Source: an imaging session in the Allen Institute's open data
# A motor cortex neuron that earned water but was busier between trials than during them

For 21 minutes, one neuron in a mouse's motor cortex controlled a water spout. The more active the cell, the faster the spout slid toward the mouth. The mouse collected 69 rewards in 96 trials, which looks like command of the cell. Yet the cell was quiet early in each trial, when its activity was needed, and busy afterwards, when its activity only delayed the next chance to drink. It was at least as active when the spout stopped just short and the mouse licked it for nothing.

The 23 cells recorded alongside it help explain why. They rose and fell together while the mouse waited. Within a fraction of a second of the tongue touching the spout, a third to a half of them brightened further and two fell quiet. The rewarded cell seems to have been following this cycle of waiting, reaching and drinking more than following the rule of the task.

## The circuit and the task

Layer 2/3 of motor cortex combines input from sensory cortex, frontal cortex and thalamus, and passes it to the deeper neurons that command movement. Other work shows that reward can reshape activity here quickly. Mice can raise the activity of a single rewarded neuron within 15 minutes (Hira et al., 2014), and nearby cells tend to change along with the rewarded ones (Clancy et al., 2014). Success is not assured: in rats, 27 of 57 conditioned motor cortex neurons increased their firing (Garcia-Garcia et al., 2020).

This session comes from one water-restricted male mouse, about 15 weeks old. A two-photon microscope followed calcium signals, an indirect measure of firing, in 24 hand-picked cells about 150 µm deep in primary motor cortex. It recorded 103 seconds of rest and then the task. The records do not give the cell type or the mouse's earlier training.

Each trial began with a tone. The spout then advanced at a speed set by how far one cell, here called the control cell, glowed above a fixed threshold. If the spout covered 7 mm within 10 seconds, a lick released water. A pause of at least 3 seconds followed. After a reward, the next trial also had to wait until the control cell had stayed below a set level for 0.2 seconds. The gain, meaning spout speed per unit of brightness, was cut twice early on and then held fixed for the last 73 trials.

Activity is given as percent above each cell's low baseline brightness, and differences as points on that scale. The signals include some light from surrounding axons and dendrites. The microscope re-centred its outline of each cell only about once a second, so a sudden shift of the brain could briefly change a cell's apparent brightness.

## 1. The control cell was more active when it could not move the spout

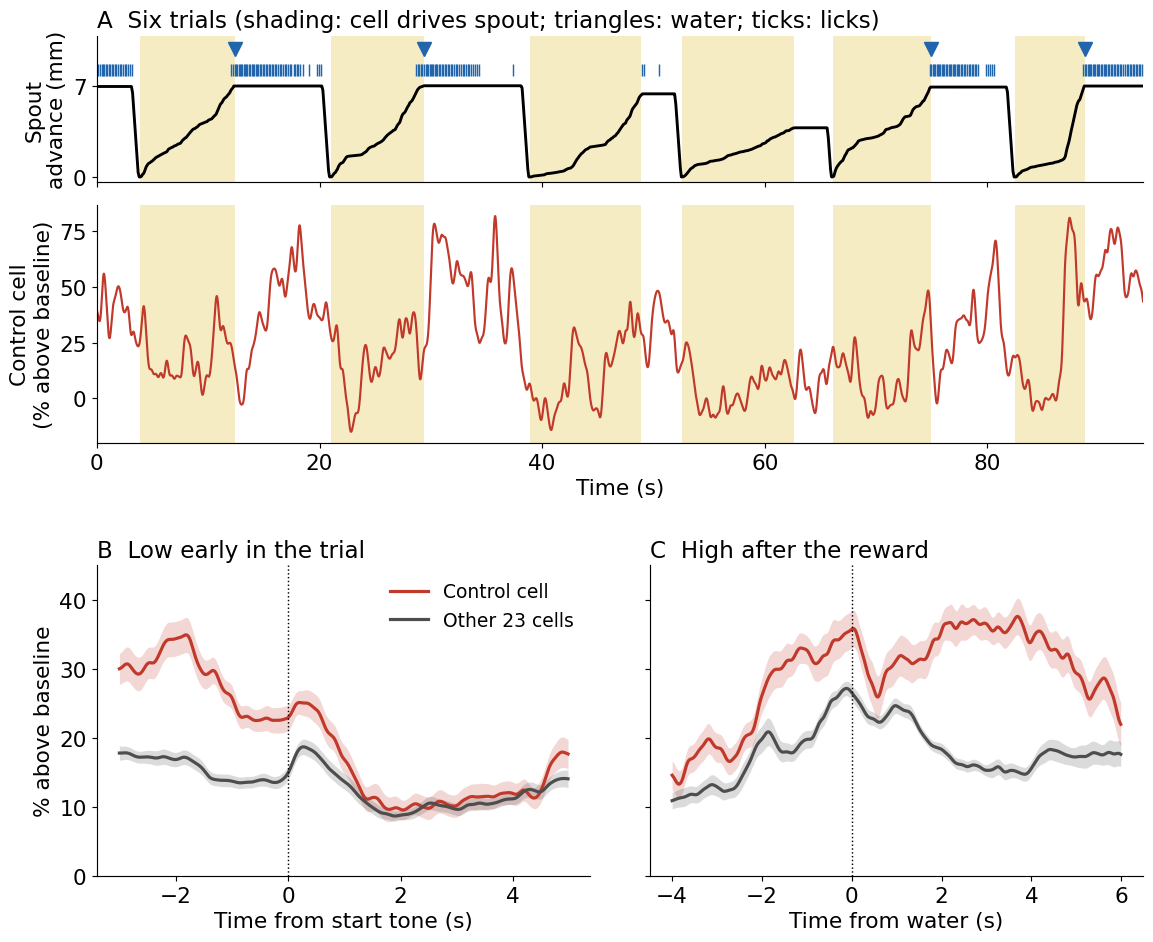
*A: the spout and the control cell over six trials. B and C: averages at the final gain, with standard errors.*

The control cell averaged 19% above baseline during trials and 30% between them. It was brighter in the pause than in the preceding trial on 81 of 96 occasions. Trials filled 56% of the time but received only 40% of the cell's above-threshold signal. Only one of the other 23 cells leaned more strongly toward the pauses.

At the final gain, the cell sank to 10% between about one and three seconds after the tone. It climbed to about 35% as the spout came close, dipped briefly at the first lick, partly because the brain shifted, and then held about 34% while the mouse drank. That plateau had a cost, because the next trial waited for it to subside. The median gap before the next tone was 5.6 seconds after a reward and once reached 17 seconds, against 3.6 seconds after a miss.

The waiting rule does not explain the trough. It was lenient at the final gain: after rewards the cell still stood at 22% when the tone came, about its overall average, and fell only afterwards. After misses, when the rule was waived, it sank almost as low, to 13%. Nor does the plateau look like a product of the brain shifting under the lens. Licking added 16 points to the cell's signal, and allowing for measured brain movement left that essentially intact.

The likely explanation is that the cell receives input tied to reaching for the spout and drinking, and gets little of it early in a trial. The task happened to ask for activity in the part of the cycle where this cell has least.

## 2. Ordinary fluctuations were enough to earn the rewards

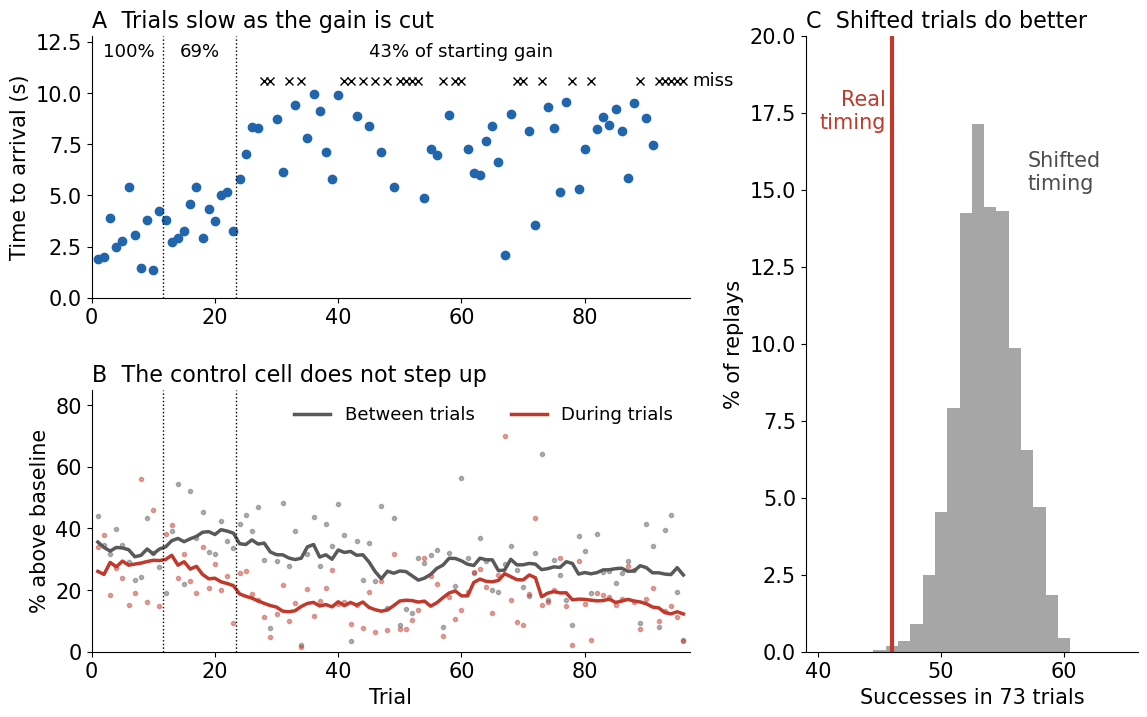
*A: the outcome of every trial. B: the control cell's activity, with running averages. C: successes when the same activity is replayed with the trials shifted in time.*

The mouse succeeded on the first 27 trials. As the gain fell to 69% and then 43% of its starting value, the median successful trip lengthened from 2.8 to 3.8 and then 8.0 seconds. The control cell did not compensate. At the final gain, the mouse succeeded on 21 of the first 36 trials and 25 of the last 37, a difference well within chance, and it missed the final five. The cell's activity during these trials showed no trend.

The threshold sat only about 5% above baseline, and the cell exceeded it about three-quarters of the time. Its resting activity, recorded before the task, would have brought the spout home in about 60% of ten-second stretches at the final gain. The real success rate was 63%. The rest period was short, so the match is rough, but it leaves little for skill to explain. Even measurement noise helped, because upward flickers advanced the spout and downward ones never pulled it back. With the fastest flicker smoothed away, 46 successes would have been 38.

The real trials were in fact badly timed for this cell. Its own activity, replayed with the trials shifted to arbitrary times, yields 54 successes on average, and does as poorly as the real 46 in fewer than 1% of replays. This does not mean that the mouse held the cell down. Shifted trials borrow activity from drinking bouts, which real trials cannot do.

One result could point toward learning. The gap between the cell's activity in the pauses and in the trials narrowed over the last 73 trials, more consistently than in any other cell (rank correlation 0.30, p about 0.01). It narrowed because the pauses grew quieter, a change that finding 7 returns to.

## 3. About half of the control cell's fluctuation was shared with other cells

The control cell did not act alone. Of all cell pairs, 97% were positively correlated during the task, with a median correlation of 0.31. One common pattern carried 35% of the variance across cells. The other 23 cells predicted 52% of the control cell's fluctuations in held-out stretches of the recording.

This organisation was in place before the first trial. At rest the cells were more tightly coupled, with a median correlation of 0.46, and the common pattern carried 49% of the variance. The pairs that were most alike at rest were also most alike in the task (correlation 0.76 across pairs).

Successful trials ended on a swell of this shared activity. In the second or so before the first lick, 23 of the 24 cells were brighter than they had been early in the trial. The average of the other cells rose from 11% to 20%. It is tempting to call this anticipation, but a spout driven by activity will tend to arrive when activity is high. Those cells were only 3 points brighter as the spout passed 6 mm than as it passed 3 mm, an unreliable difference. The control cell was 10 points brighter, so it may have some real sensitivity to the approach.

The start of a trial had a weaker effect. Sixteen cells brightened briefly after the tone, and the average rise was about 4 points. The rise was not detectable after misses, so it may be a rebound from the enforced wait or a reaction to the spout withdrawing.

Movement is known to shape activity across much of the mouse brain (Wang et al., 2025), and fidgeting or arousal is the most plausible source of the common swell. Neither could be assessed here. Light from surrounding fibres must also inflate the correlations, so they should not be read as evidence of direct connections.

## 4. The first lick excited many cells and suppressed two

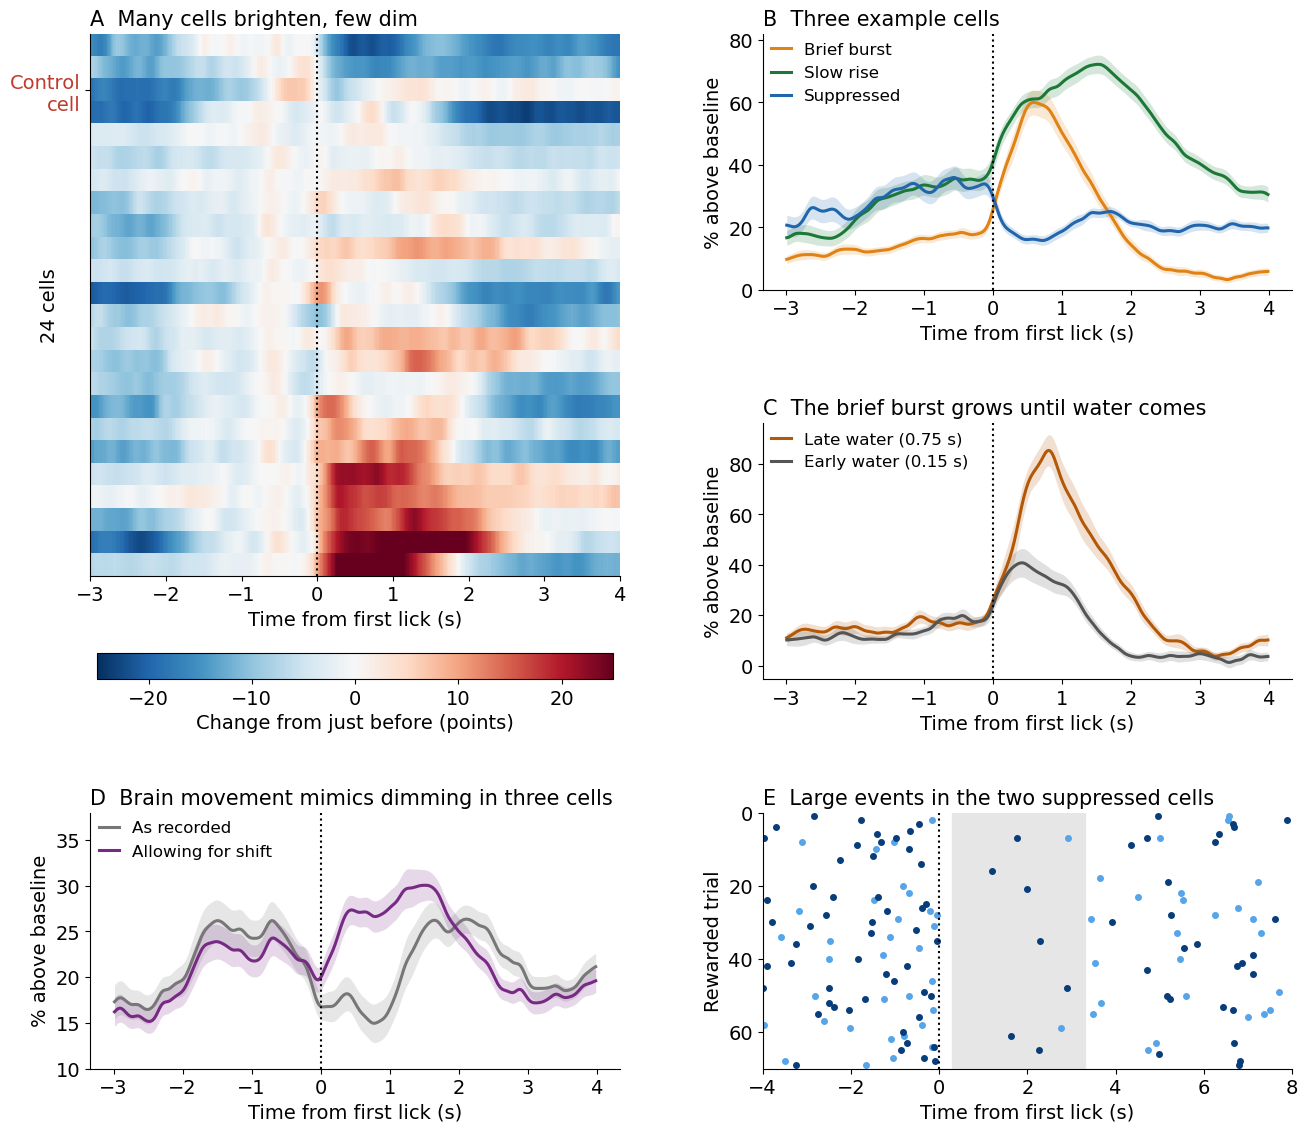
*A: all cells, ordered by their response on half of the rewarded trials and shown for the other half. B: three contrasting cells. C: the brief-burst cell when water followed contact early or late. A to C allow for brain movement. D: the average of three cells whose dip is due to that movement. E: each dot is a large calcium event, with one shade of blue per cell; the grey band marks early drinking.*

The cells parted ways when the tongue met the spout. Within 0.7 seconds, eight brightened reliably, or twelve after allowing for brain movement. The sharpest responder, a brief-burst cell, jumped by 35 points and rose on 64 of 69 rewarded trials. It was back down within about two seconds, although licking continued at around seven licks per second. A slow-rise cell peaked about 1.5 seconds after contact.

Six cells appeared to dim, but only two were clearly suppressed. The brain slid sideways by 3 to 4 µm as licking began, and the other four sprang back by 12 to 20 points the instant their outlines were re-centred. The shift accounts for the whole dip in three of them. The fourth was the control cell, whose dip shrank from 11 points to an unreliable 5.

The rises belonged to licking and did not need water. The mouse usually touched the spout just before it finished its trip, a median of 0.4 seconds ahead of the reward. Three of the fast-rising cells reached half their response within 0.2 seconds of contact, whether water followed in about 0.15 or 0.75 seconds. Licks at a dry spout produced a similar pattern across cells (correlation 0.81).

The brief-burst cell behaved as though water switched it off. It began rising at contact on both kinds of trial and kept climbing until about the time water arrived. It peaked at 41% when water came early and at 85% when it came late.

Neither a uniform background glow nor the measured shift explains such different time courses. The cells probably receive different mixtures of tongue and jaw commands, touch and local inhibition. Those inputs arrive too close together to be separated here.

## 5. Two independent cells nearly stopped during drinking

The two suppressed cells stood apart. While the spout approached, they produced large calcium events, rises of at least 40 points, at 10 and 14 per minute. In the first three seconds of drinking, those rates fell to 0.6 and about 2 per minute. Over the rest of the session they averaged about 5 and 8, so drinking took them well below their usual level. Both had completed half of their fall within 0.15 seconds of the first contact.

They were also the two cells least tied to the common signal. Each correlated with the rest of the population at about 0.25, against 0.53 for the typical cell, and they were already the two most independent cells at rest. Brain movement explained about a fifth to a quarter of their dimming. Falls of 12 and 16 points remained after allowing for it, as did the loss of large events.

One guess is that these cells serve something the mouse does while waiting, such as a paw or postural movement, which stops when it drinks. Another is active inhibition. In mouse premotor cortex, fast-spiking inhibitory neurons fire earlier and for longer than pyramidal cells during licking (Giordano et al., 2023), and similar cells could impose such a pause here.

## 6. A near miss drove the control cell at least as hard as water did

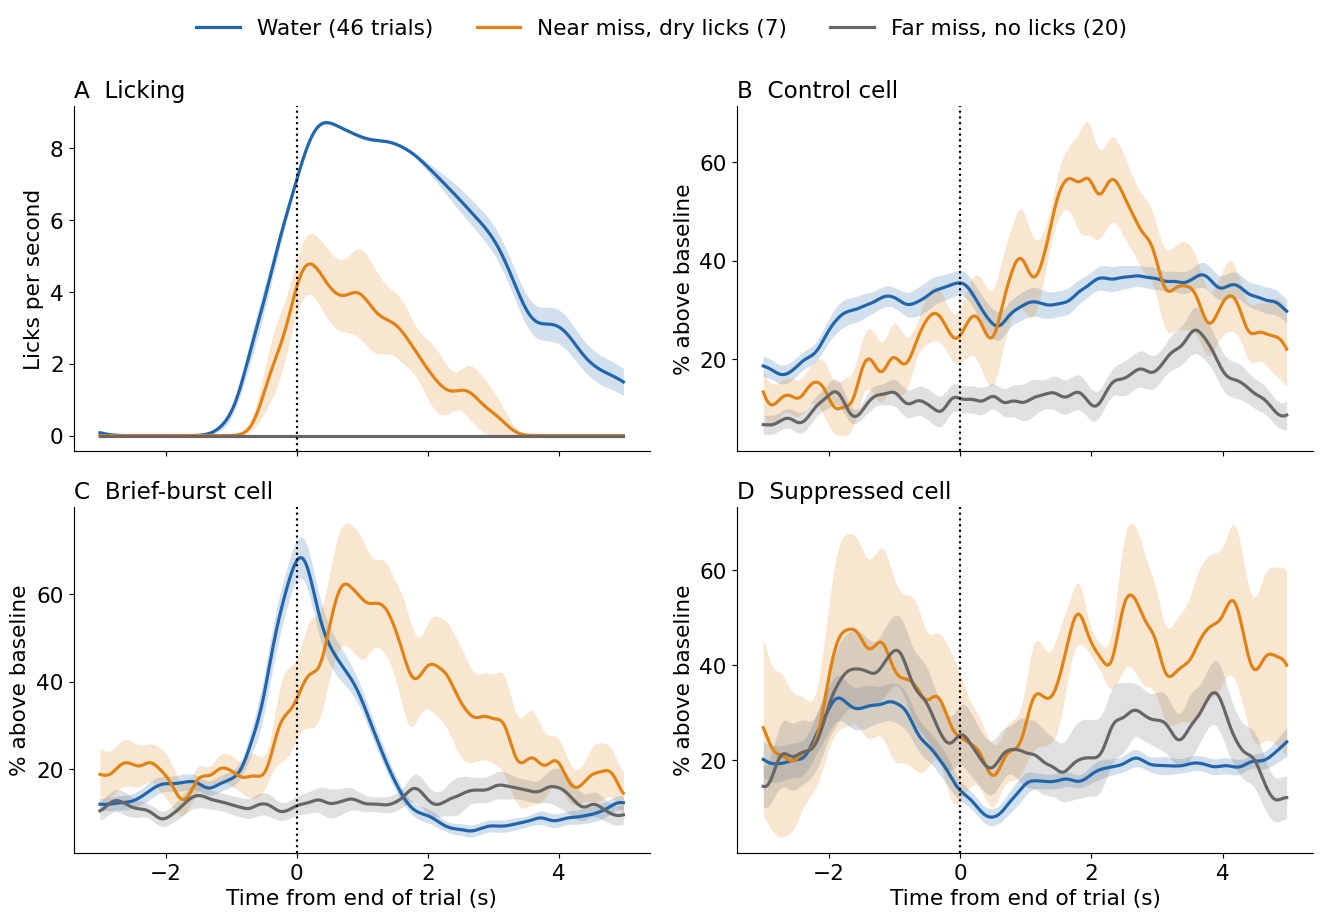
*Licking and three cells around the end of trials at the final gain. Bands are standard errors.*

When time ran out, the spout stayed where it was for about three seconds. On seven misses it stopped within 0.7 mm of its goal, and the mouse licked it and got nothing. On the other 20 it stopped farther away and the tongue never touched it.

One to three seconds after a near miss, the control cell stood at 50% above baseline. It stood at 34% after water and 14% after a far miss. It rose after all seven near misses, by 30 points on average, while far misses left it essentially unchanged. The mouse made only about two contacts per second in this window, against seven when drinking. The cell therefore did not need water, did not count licks, and did not signal failure in general.

Its excess over rewarded trials is less certain. That difference is modest for so few trials (p = 0.02, before allowing for 24 cells), and only four of the seven near misses clearly exceeded the rewarded trials around them. Four other cells showed firmer differences, all in the same direction. The brief-burst cell stayed on, at 44% against 13%, though a later start to licking contributes to this. One of the suppressed cells came back strongly, at 44% against 17%, and exceeded nearby rewarded trials all seven times.

Motor cortex is known to carry signals about success and failure (Levy et al., 2020; Viaro et al., 2025), and these cells could be reporting an expected reward that failed to come. A plainer guess fits equally well. They may follow the effort of straining toward a spout at the edge of reach, an effort that water brings to an end.

## 7. Cells kept their roles, while the control cell's drinking plateau faded

No cell was indifferent to the task. All 24 varied around the first lick more than chance allows, although hand-picking and shared background light make that fraction a poor guide to the wider cortex. Allowing for brain movement, each cell's time course was similar in the first and second halves of the session, with a median correlation of 0.85, against 0.57 between different cells. Every cell that stepped reliably up or down at contact kept its direction. The brief-burst cell's time course was almost unchanged, at 0.99.

The sizes of the responses were less stable. Between the first and last 23 rewards, half of the cells changed their brightness during drinking, most by under 10 points. The control cell fell furthest, from 47% to 27%, while the slow-rise cell grew from 44% to 63%. The early rewards came at easier gains, when the control cell's baseline was also about 10% brighter. Its plateau nevertheless fell within the final gain alone, from 42% to 28%, although two other cells dimmed about as much. Its activity just before the first lick held at about 35%, partly because the spout arrives only when the cell is active.

The control cell thus lost some of the activity that delayed trials. There is a precedent: motor cortex cells stimulated just before reward became more active, while those stimulated 2.5 seconds after it became less active (Hira et al., 2014). But the imaged tissue also crept sideways by roughly 5 µm during the session and drifted in depth, and these trends cannot be separated from that drift. Waning thirst is another candidate, since drinking bouts at the final gain shortened from 34 licks to 28. The fading plateau is a hint of plasticity and no more.

## What this session suggests

In this one mouse, a rewarded neuron stayed embedded in a circuit organised around getting to the spout and drinking from it. Ordinary fluctuations, about half of them shared with other cells, supplied enough activity to earn water. Tongue contact then excited many cells and quieted two, in a pattern that lasted the session. The control cell was busy when the spout was nearly home or being licked, with or without water, situations that arise only when the cell's work is nearly done.

If such a cell is to come under real control, the mouse may need to call up that reaching state seconds earlier, at the tone. That is a guess, and it predicts that learning would appear first as a filling-in of the trough early in the trial. Here the trough rose from 9% to 13% between the two halves of the final gain, too little to be sure of.

